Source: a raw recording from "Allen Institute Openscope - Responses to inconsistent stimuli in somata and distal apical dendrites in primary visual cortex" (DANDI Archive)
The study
Mice were habituated to head-fixation and consistent visual sequences, then shown occasional inconsistent events over several imaging sessions. Pyramidal-neuron cell bodies or distal apical dendrites of layer 2/3 or layer 5 were imaged in primary visual cortex, one plane type per mouse, to compare responses and their change with experience.

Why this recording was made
It is one of many in the collection and was not chosen for what it shows. Awake male, 90 days old, Cux2-CreERT2;Camk2a-tTA;Ai93, on a running disc. GCaMP6f brightens when calcium rises. Single plane 75 µm deep, aimed at layer 2/3 distal apical dendrites; a few cell bodies may be included. Left: fluorescence. Right: dF/F of the same field against each pixel's clip median, black 0% to white +140%, dim pixels damped; steadily bright structures therefore look dark there. 160 frames, 0 to 47.58 s, about 0.3 s each (9 raw frames averaged, so fast events are blurred); 1.04 µm per pixel; motion-corrected by the authors, lightly smoothed. Squares flow leftward (temporal to nasal) throughout at 50 degrees/s; 25% reverse from 14.1 to 16.1 s. The mouse runs until about 20 s, is still until about 36 s, then runs again; the pupil is smaller during the still period.

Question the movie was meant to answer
Does dendritic calcium change during consistent or inconsistent flow, or with running, and where and when?

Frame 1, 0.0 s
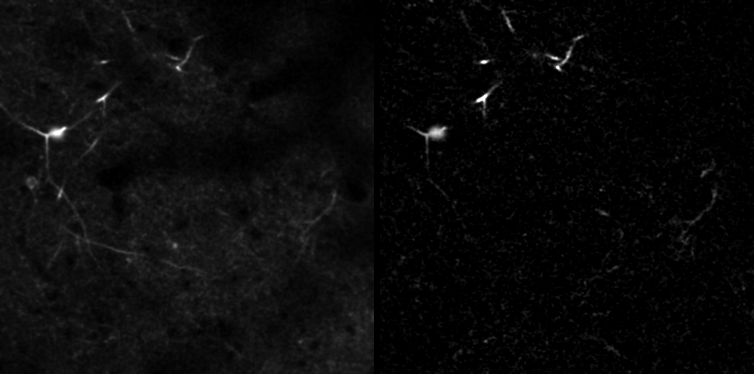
These are the upper dendrites of layer 2/3 pyramidal neurons in mouse visual cortex, labelled with GCaMP6f and cut by one optical plane 75 µm deep. In such cells, apical tufts are known to receive long-range feedback along with local input. Calcium enters through NMDA receptors and voltage-gated channels, during local dendritic spikes or when somatic action potentials propagate back into the tuft. The experiment asks whether visual flow that violates a learned pattern, or a change in locomotion, alters this dendritic calcium.

At the start the mouse is running and all squares flow consistently, and a sparse set of dendrites is already active. A thick bright body gives off thin branches that are raised along with it, so these probably belong to one neuron. The body may be a superficial soma or an apical trunk crossing the plane. A forked dendrite nearby and a branched one farther off stand well above their own medians, while a fine arbor across the field is only weakly raised. Most other processes, including the long thin dendrites below the bright body, sit near baseline. Because these signals began before the clip, one frame cannot tie them to running or flow, or separate back-propagated spikes from local dendritic events.

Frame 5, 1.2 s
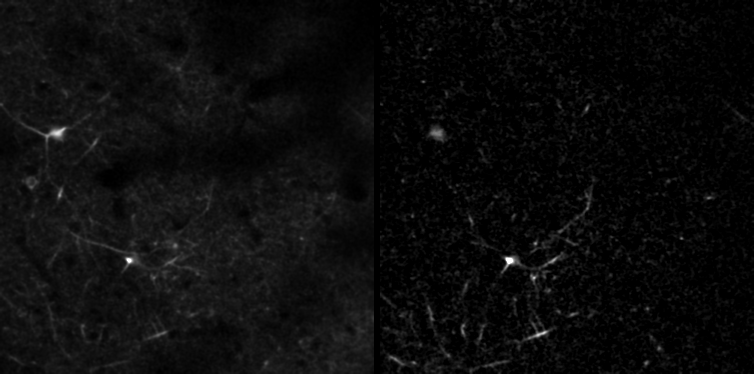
Activity passes from one set of dendrites to another within about a second, although running and visual flow continue unchanged, so neither a flow violation nor a change in locomotion explains the turnover. The forked dendrites active at the start lose most of their calcium signal by 0.6 s, a decay compatible with calcium extrusion and GCaMP6f unbinding once input stops. The thick body stays raised while its thin branches fall toward baseline, as expected if its larger volume relative to membrane clears calcium more slowly, though continued firing could do the same.

After brief, weak signals in a few short segments, a compact node and several branches radiating from it light up together between 0.9 and 1.2 s. The node is probably an apical trunk dividing in this plane. Such shared activation favours back-propagating spikes or a tuft-wide event over input to a single branch, but 0.3 s sampling hides its direction. Scattered thin dendrites farther below rise too; whether they belong to the same neuron is unclear.

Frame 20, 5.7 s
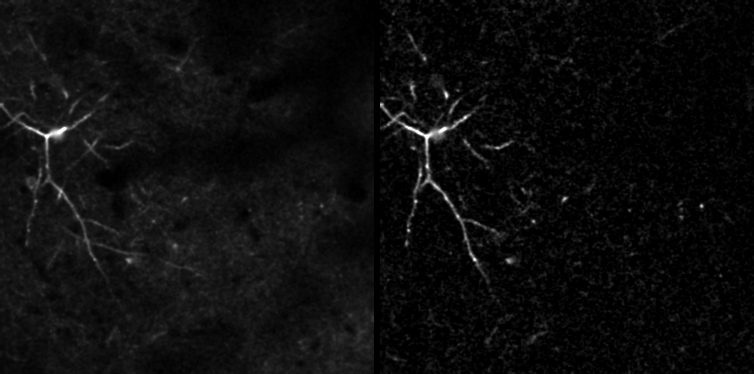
One neuron now fills most of its visible arbor with calcium: its branches are at baseline at 5.4 s and about 70% above it by 5.7 s, rising together within one 0.3 s sample through successive forks and well over 100 µm away. Such a spread favours a burst of back-propagating spikes, perhaps boosted by dendritic calcium spikes, over input to one branch. It also strengthens the case that these branches belong to one cell. The body had faded over about 3 s and now rises at least as strongly as its branches, so it shares the burst.

Before this, activity kept changing hands. A distant branched dendrite was active at 1.5 to 1.8 s and another arbor at 2.1 to 2.4 s; most of the field was quiet by 2.7 s. The forked dendrites seen at the start fired again at 3.9 s, roughly doubling their fluorescence, and once more at 4.8 s, which supports their being one cell. The earlier node dimmed without going silent, rebrightened by 4.8 s, then fell as its neighbour peaked, so the two probably fire independently. With running and consistent flow continuing throughout, neither a flow reversal nor a running transition explains these events.

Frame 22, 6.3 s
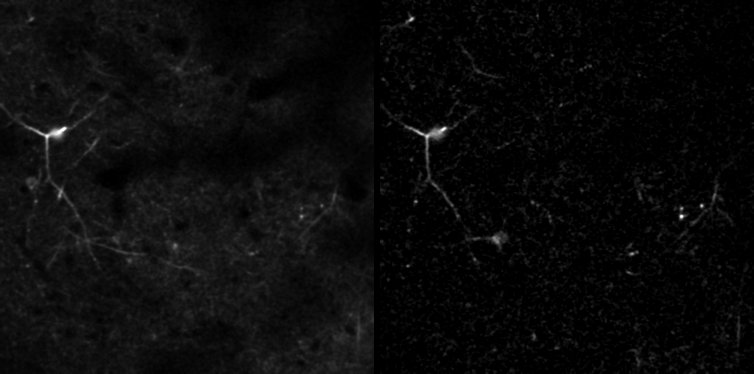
The large arbor is clearing its calcium while other neurons become active, so the burst was brief and confined to part of the field. Its branches are still strongly raised at 6.0 s, then drop sharply by 6.3 s. The thin side and distal branches fall most, while the thick body and the segments nearest it stay raised, which fits faster extrusion in thin processes, or less residual spiking calcium reaching them. Short separate dendrites beside the body fade with the arbor and may be pieces of the same tuft passing in and out of the plane.

As it fades, a rounded swelling with a thin process rises beside the long lower dendrite and persists. It is probably a small soma or dividing trunk of another cell, since its process seems only to cross that dendrite. Across the field, puncta brighten by 6.0 s and a branched dendrite beside them by 6.3 s; whether they are connected is unclear. Running and consistent flow continue, so this turnover still looks cell-specific.

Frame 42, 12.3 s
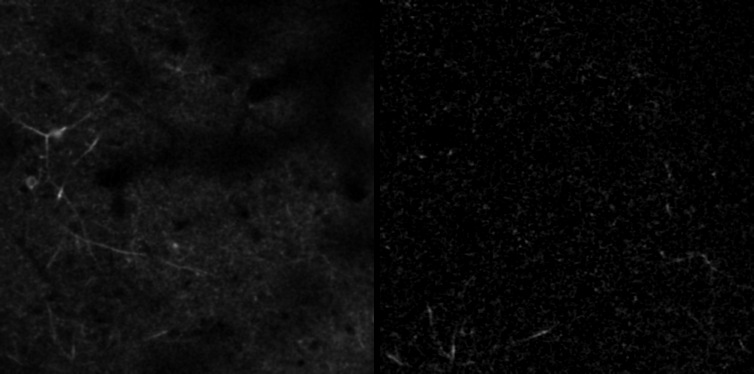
The tufts keep producing brief, cell-specific calcium events separated by near-silence, so the network was already fluctuating before any flow reversal. The large arbor's thin branches reach baseline by 7.2 s, whereas its thick body declines slowly until about 9.0 s, which supports slower clearance in the larger compartment. The body then rises again to about 20% at 9.6 s with faint nearby branches, so a little new activity follows. The rounded swelling is gone by 7.2 s.

At 8.4 to 8.7 s the compact node seen at 1.2 s lights up again with the same radiating dendrites, strengthening the case for one tuft reached by back-propagating spikes or a dendritic spike. Only a trace remains at 9.3 s. By 10.2 s a long curved dendrite passing under the thick body, and a second small node near that body, are active while the body stays near baseline; these probably belong to other cells.

The strongest event comes next: from 10.5 to 11.1 s the forked dendrites active at the start fire together again, more than doubling their fluorescence, and fade by 11.7 s. Isolated spots at 7.2 and 11.4 s could be local inputs or steeply crossing dendrites. By 12.3 s only a few peripheral dendrites are raised, all under unchanged running and flow.

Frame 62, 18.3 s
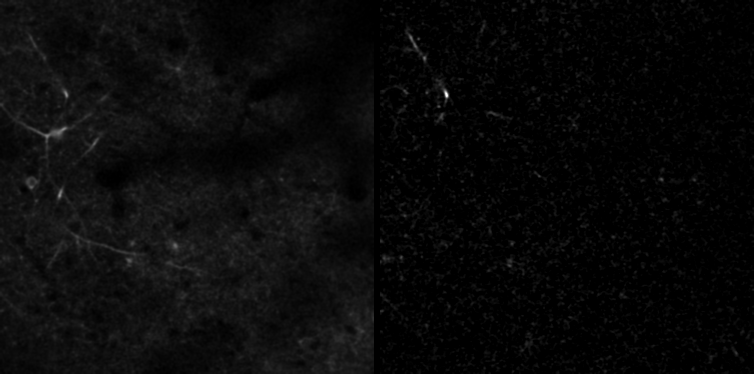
During the flow reversal, from 14.1 to 16.1 s, the large arbor fires once, weakly, while the field as a whole shows no obvious response. About half a second after the reversal begins, by 14.7 s, its body and main branches rise together to roughly 25% above median, a third of the 5.7 s burst, and are almost back to baseline by 15.0 s. A visual response is possible. However, an event of nearly the same size and pattern occurred at 13.2 s, under consistent flow, and had cleared by 13.8 s, so one coincidence cannot separate a response from ongoing firing. Weak but arbor-wide rises fit a few back-propagating spikes. In both events a bead on the longest branch brightens far more than its shaft, perhaps a spine or swelling where synaptic calcium adds to the spikes.

Other dendrites take turns during the reversal: separate segments at 15.0 s, edge dendrites at 15.6 s, and the small node near the thick body with its long process at 15.9 s. No more of the field is active than in the seconds before, so there is no general rise or suppression. After consistent flow returns, a peripheral group is active at 17.4 s and quiet by 18.3 s, when the node near the quiet body fires again, as it also had at 13.8 s. One trial cannot exclude weak or cell-specific responses. The mouse runs throughout, slowing toward the end.

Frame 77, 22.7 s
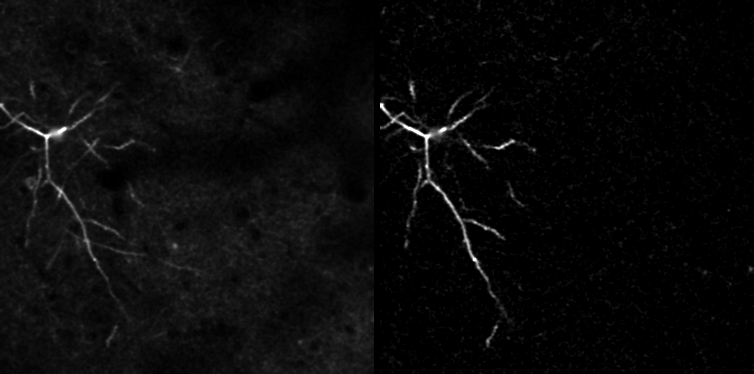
The large arbor fires again within about 3 s of the mouse stopping, so running is not required for a tuft-wide event in this neuron. Its branches are at baseline at 22.1 s, about half risen by 22.4 s and strongly raised by 22.7 s, out to distal forks. The thick body barely changes at 22.4 s and then catches up, as expected if its larger volume fills more slowly. Isolated segments beside the body and beyond the longest branch join in, which supports their being parts of the same tuft leaving and re-entering the plane. The crossing lower dendrite stays near its median and probably belongs to another cell. A burst of back-propagating spikes, perhaps with dendritic spikes, remains the likeliest cause. The forked dendrites brighten briefly at 22.4 s too, so a second neuron may share the input that starts the burst.

Around the stop, near 20 s, the node near the body was active with faint curved branches at 19.2 to 19.8 s, the forked dendrites fired weakly at 20.0 s, the field was silent from 20.3 s, and the node was active again at 21.2 s with some of the same branches. The brief quiet could reflect falling arousal, but similar lulls occurred during running. Consistent flow continues, so no visual change explains the burst.

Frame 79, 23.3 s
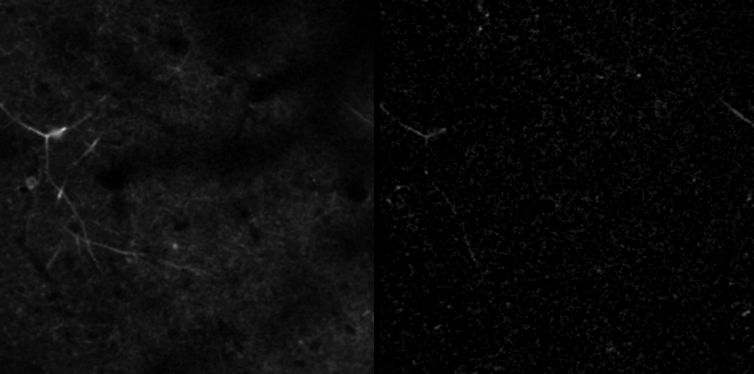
The large arbor ends its burst and clears most of its calcium within about 0.6 s, so its stationary-period event was a short discharge, not a sustained shift in activity. By 23.0 s the thin side branches and isolated segments have nearly vanished, while the main branches are much weaker but still continuous. By 23.3 s only traces remain near the body and along the long main dendrite. This order fits faster clearance in thinner processes, and the overall speed is close to what is known for GCaMP6f decay, which suggests that little further spiking followed.

The thick body fades almost as completely as its nearest branches, unlike its lingering signal after the 5.7 s event. That earlier tail may therefore have included continued firing, not slow clearance alone.

At 23.3 s a dendrite at the opposite edge of the field becomes active, probably in another cell. The mouse remains still and flow consistent, so neither changed with this handover.

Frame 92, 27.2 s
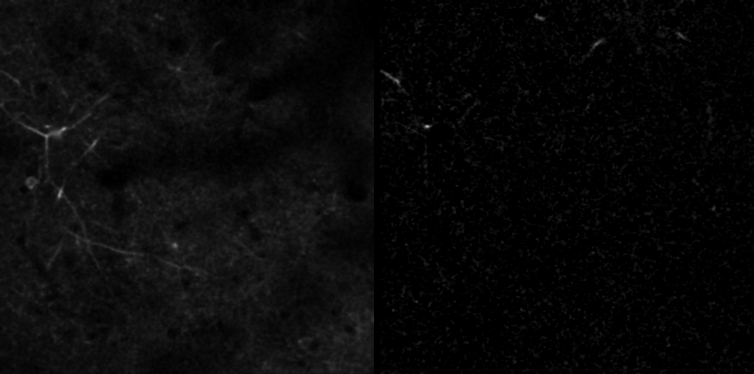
With the mouse still and flow consistent, the tufts keep producing brief events in different cells around a lull of about 1.5 s. At 23.9 s, a branching dendrite far from the large arbor lights up at its node, side branch and long beaded process together. This shared rise favours back-propagating spikes or a dendritic spike. It is gone by 24.5 s, so it was probably a very short discharge.

Almost nothing is raised from 24.5 to 26.0 s, apart from isolated segments toward the end. Lower arousal could contribute, but similar lulls occurred during running. At 26.6 s, the node near the thick body and its long process, the pair active around the stop, fire again while a small, distant fork becomes active. This neuron therefore fires both running and still. Both have faded by 27.2 s, when other short segments take over.

The large arbor stays near baseline, with at most a faint trace in its branches. A compact spot beside its fork brightens alone at 27.2 s, perhaps a spine with local synaptic calcium entry or another cell's dendrite crossing the plane steeply.

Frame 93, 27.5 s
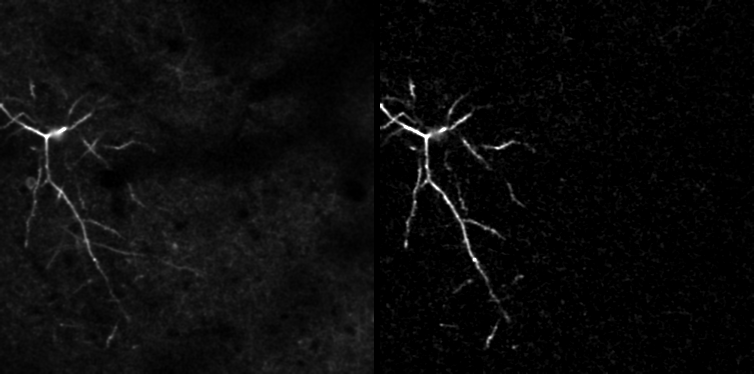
The large arbor fires its second burst since the mouse stopped, about 5 s after the last, again with no change in flow or running. Within one 0.3 s sample, its branches go from a faint trace to strong calcium out to their far tips, while the thick body rises proportionally less. So fast and complete a rise again favours back-propagating spikes, perhaps with dendritic spikes; averaging hides where it began.

The isolated segments beside the body and past the longest branch rise again, strengthening the case that they belong to this tuft. Where two dendrites cross near the body, only one lights up, so the other is probably another cell's.

The compact spot beside the fork no longer stands out during the burst, which weakens the idea that it was a spine of this neuron. The other segments active at 27.2 s have faded and the rest of the field is quiet, so this is one cell's discharge, not a shared arousal response.

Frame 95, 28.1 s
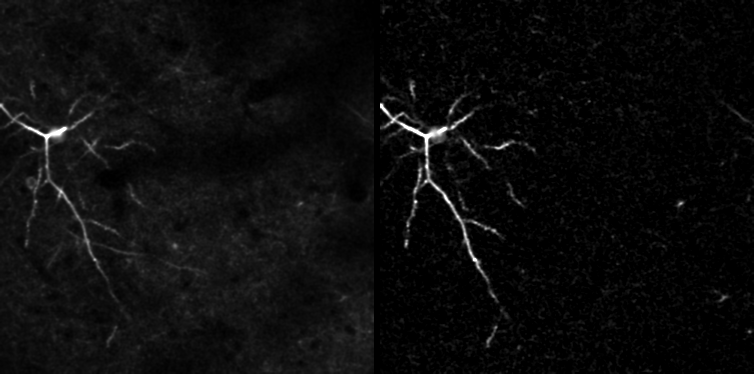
The large arbor keeps discharging instead of ending as it did after its first stationary burst: about 0.6 s on, calcium is still high from the main forks to the far tips. The branches and isolated segments weaken together at 27.8 s, then recover by 28.1 s, when the thick body reaches its highest level so far in this discharge. A second volley of back-propagating spikes, adding to calcium left from the first, explains this best: steady dendrites and landmarks keep their position and brightness through the dip, so a depth shift is not evident.

A curved process under the body brightens at 27.8 s and stays raised at 28.1 s. It is the long curved dendrite that fired at 10.2 s without the arbor, so it probably belongs to another neuron now active beside it.

A few short segments near the far end of the longest branch fade and do not return with the arbor, so they may belong to other cells or to branches less strongly reached by spikes.

By 28.1 s, a spot, a small fork and an edge dendrite across the field also become active, probably in other neurons. The mouse stays still and flow remains consistent, so neither changed with these events.

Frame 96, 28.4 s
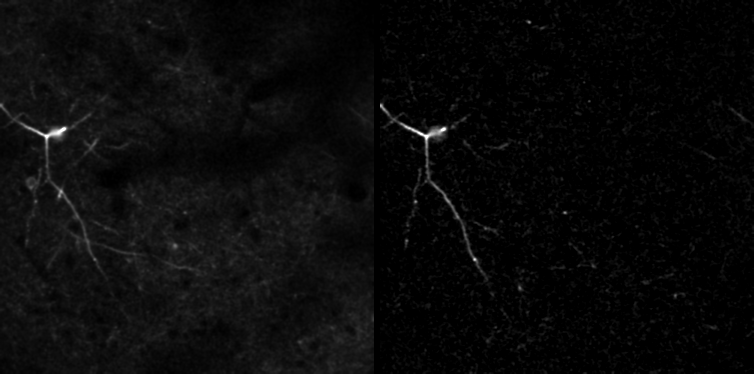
The large arbor's discharge has stopped or nearly stopped, and its dendrites are clearing calcium everywhere at once. Within 0.3 s the main branches lose much of their signal but stay continuous. The thin side branches and isolated segments fade nearly to baseline, and the piece beyond the longest branch disappears. The thick body changes least. As after the 5.7 s burst, this gradient fits faster extrusion in thin processes, though a last few spikes reaching mainly the proximal dendrites would look similar. The body had faded along with its branches at 23.3 s, so this longer discharge probably loaded it with more calcium.

Small beads on two branches stay brighter than the shaft around them; they may be swellings or spines that clear more slowly.

Elsewhere, the spot and small fork seen at 28.1 s fade, the edge dendrite weakens, and a few other short segments appear faintly. The mouse is still and flow consistent, so neither explains the ending.

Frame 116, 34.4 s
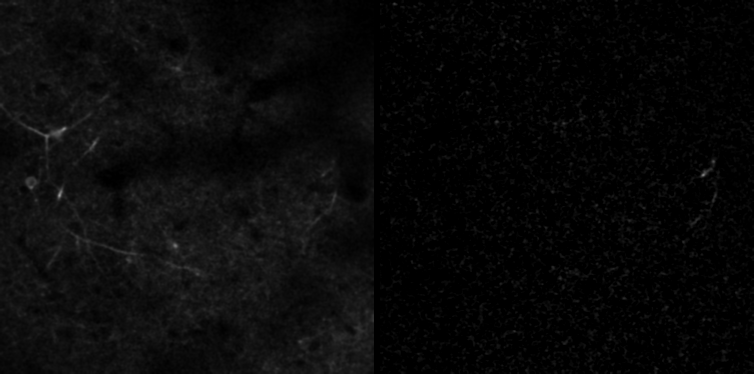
The large arbor falls quiet after its long discharge, and one other neuron takes over much of what follows. At 29.3 s only the thick body and traces beside it remain raised, fitting slower clearance there, and by 30.5 s the body is at baseline.

The long curved dendrite passing under the body lights up again, at 29.0 s, from 29.9 to 30.8 s and most strongly at 32.6 to 32.9 s, when its fluorescence nearly doubles while the arbor's branches stay quiet. It therefore belongs to a different neuron, and its presence at 27.8 s was its own activity. Several short segments beyond the body rise with it each time and are probably pieces of the same tuft. This cell had fired only briefly while the mouse ran, so it seems at least as active at rest.

Elsewhere events are sparse: several compact spots flash together at the far margin at 31.4 s, perhaps one tuft crossing the plane steeply, others flash in mid-field at 33.2 s, and by 34.1 to 34.4 s the distant branched dendrite of 1.8 s is weakly active. Near-silence separates these events. Low arousal while still may contribute, but lulls also occurred during running, and flow is unchanged.

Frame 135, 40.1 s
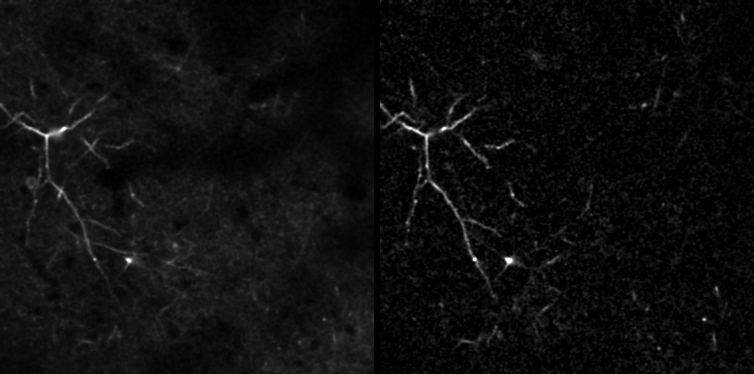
Activity returns from near-silence around the renewed running at about 36 s, and it still appears in different neurons at different times. The curved dendrite fires again at 34.7 and weakly at 35.6 s, still before the run. At 35.9 s the large arbor flickers weakly along its main branches as the forked dendrites seen at the start begin to rise; by 36.2 s these more than double their fluorescence. They nearly vanish by 37.4 s, return in the same pattern at 38.3 and 39.2 s, and are almost gone by 40.1 s. Such repeated co-activation favours one tuft crossing the plane in pieces, reached by back-propagating spikes or dendritic spikes, though synchronised neighbours remain possible.

The compact node, silent through the whole still period, fires strongly at 37.7 to 38.0 s with the radiating dendrites it showed at 1.2 and 8.4 s, and a distant forked dendrite joins at 38.0 s. The node fades by 39.2 s and is active again at 40.1 s, when the large arbor fires out to its fine branches, about 4 s after running resumes. Steady landmarks hold their brightness, so a depth shift is not evident. Arousal could promote this clustering, but the node had also been nearly silent for the last 10 s of the earlier run, flow is unchanged, and one running onset cannot establish a cause.

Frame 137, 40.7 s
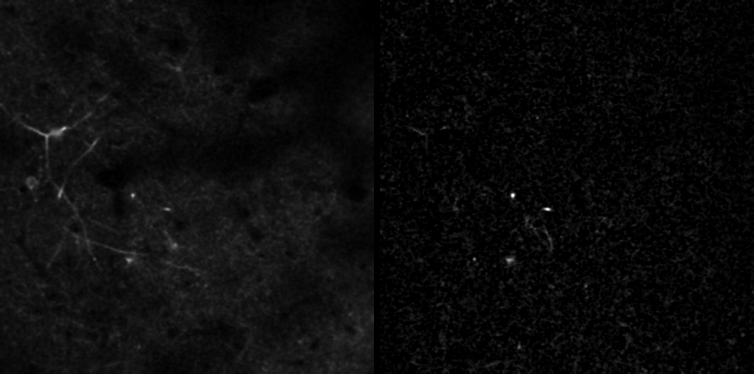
The large arbor has ended this discharge and cleared its calcium within about 0.6 s, so its firing during renewed running was as brief as its first burst after the mouse stopped. At 40.4 s its thin branches and isolated segments are weak while the main branches still carry some signal; by 40.7 s only traces remain near the body. The bead on the longest branch, which also outshone its shaft at 13.2 and 14.7 s, outlasts it again, so it is probably a swelling or spine that gains more calcium or clears more slowly.

The compact node loses its thin radiating processes first, stays bright at 40.4 s, then fades, which fits a larger compartment or slightly longer firing.

By 40.7 s a compact spot and a nearby short segment are strongly active, with faint curved processes below. The spot lies on an isolated segment that rose with the arbor at 40.1 s, so it may be a spine or local input on that segment, or another cell's dendrite crossing the plane there. Scattered segments elsewhere vanish by 40.4 s along with the node's processes, as brief discharges in thin dendrites would. Flow and running continue.

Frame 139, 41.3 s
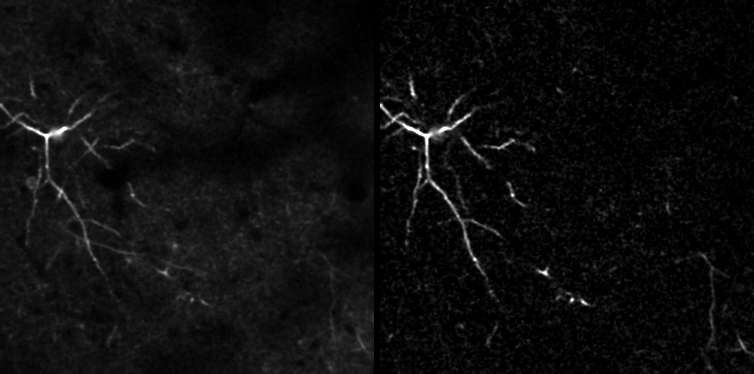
The large arbor fires again about 1.2 s after its 40.1 s discharge, so after running resumed this neuron produces two separate bursts close together. Only traces remain in it at 41.0 s. By 41.3 s its main branches, fine side branches and isolated segments are strongly raised together, while the thick body rises slightly less, again favouring back-propagating spikes or a tuft-wide event. Renewed running may raise excitability, but the arbor also produced two volleys about 0.6 s apart while the mouse was still, and flow is unchanged.

A small node and beaded pieces beyond the arbor light up with it; they were already active at 38.3 s while the arbor was quiet, so they probably belong to another cell. The distant forked dendrite that fired at 38.0 s was raised by 41.0 s, also before the arbor, and is probably a different neuron. The spot and segment bright at 40.7 s lose most of their signal within 0.3 s, about as fast as other thin dendrites here clear. Steady dendrites do not dim at 41.3 s, so the arbor-wide rise is not a change of imaging depth.

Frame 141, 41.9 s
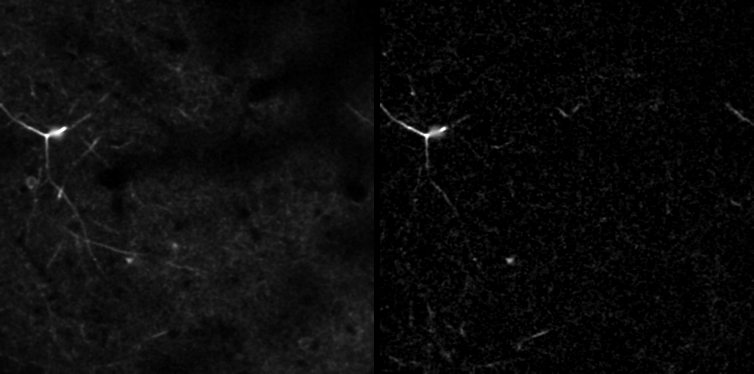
The large arbor holds its second burst for about 0.3 s and then clears, keeping calcium mainly at its centre. At 41.6 s its branches are only slightly weaker out to their tips, while the body climbs further. By 41.9 s the thin side branches and isolated segments are almost gone, and a graded signal remains along the main branches nearest the thick body. The body itself stays strongly raised, as expected if two closely spaced bursts add calcium to a slowly clearing compartment, though a few last spikes confined to proximal dendrites could also contribute.

The small node and beaded pieces beyond the arbor largely fade by 41.6 s while the arbor stays bright, which again suggests another cell; the arbor's own thin side branches lose calcium just as fast in the next sample. The compact node lights up at 41.6 s and is fading by 41.9 s, when a small fork and two peripheral dendrites become active, probably in other neurons. Running and consistent flow continue, so neither marks this turnover.

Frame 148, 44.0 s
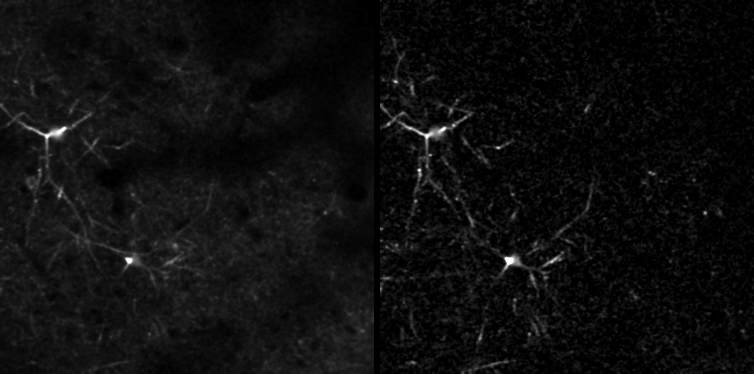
Two neurons discharge together after a lull of about 1.5 s: between 43.7 and 44.0 s, the large arbor fires again while the compact node lights up with its radiating processes, including a long curved one. The node shows the same radiating pattern it had at 1.2, 8.4 and 38.0 s, which strengthens the case that it is a small soma or dividing trunk. Both cells were also active at 40.1 and 41.6 s, but the node fired without the arbor at 1.2, 8.4 and 38.0 s, and the arbor fired without the node while the mouse was still. They are therefore probably separate cells that sometimes share input.

This arbor event weakens with distance: the main branches near the body rise to about 50% above median but the long branch only to about 15%, whereas earlier strong bursts reached it almost fully. Fewer or slower back-propagating spikes, attenuating outward, would explain this. Steady landmarks neither move nor dim, though a small tilt of the plane cannot be excluded.

Beforehand, the arbor's branches faded by 42.5 s while its body held a plateau of about 20 to 25% until 43.7 s. Clearance alone would have emptied it, as it did after the 28.1 s discharge, so low-rate firing probably continued. Separate spots and the small node beyond the arbor flashed at 42.2 s, and an edge dendrite at 43.4 s. Flow is unchanged, so it did not trigger the joint discharge.

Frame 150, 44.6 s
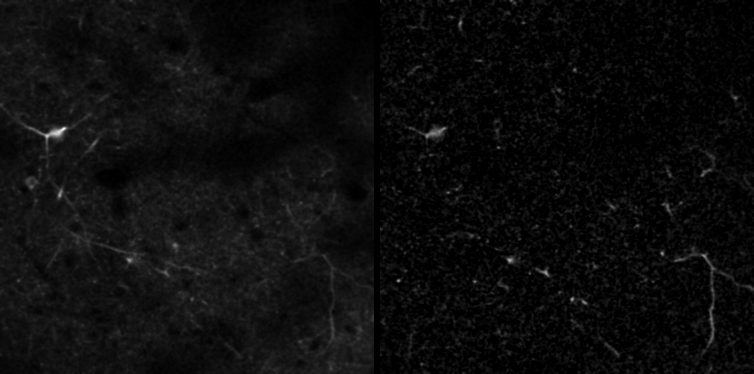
The joint discharge ends at different rates in the two neurons, and activity passes to dendrites across the field. By 44.3 s the compact node's radiating processes have nearly vanished, including the long curved one, while the node itself stays bright. The large arbor still carries calcium along its main and side branches. By 44.6 s the arbor keeps a moderate signal in its body and only weak ones in the nearest branches, and the node is faint. Faster clearance in thin processes explains much of this, and the different timing again suggests two cells. The node's processes also collapsed within 0.3 s after its 38.0 s discharge, so their abrupt loss is usual for this cell.

A straight dendrite beyond the node is active at 44.3 s and fading by 44.6 s, when the separate small node seen at 41.3 s and the distant forked dendrite fire again. The forked dendrite's three branches rise together within one sample, favouring back-propagating spikes or a dendritic spike in another neuron. Fine pieces beyond it rise too, but their connection is unclear. Running and flow continue unchanged.

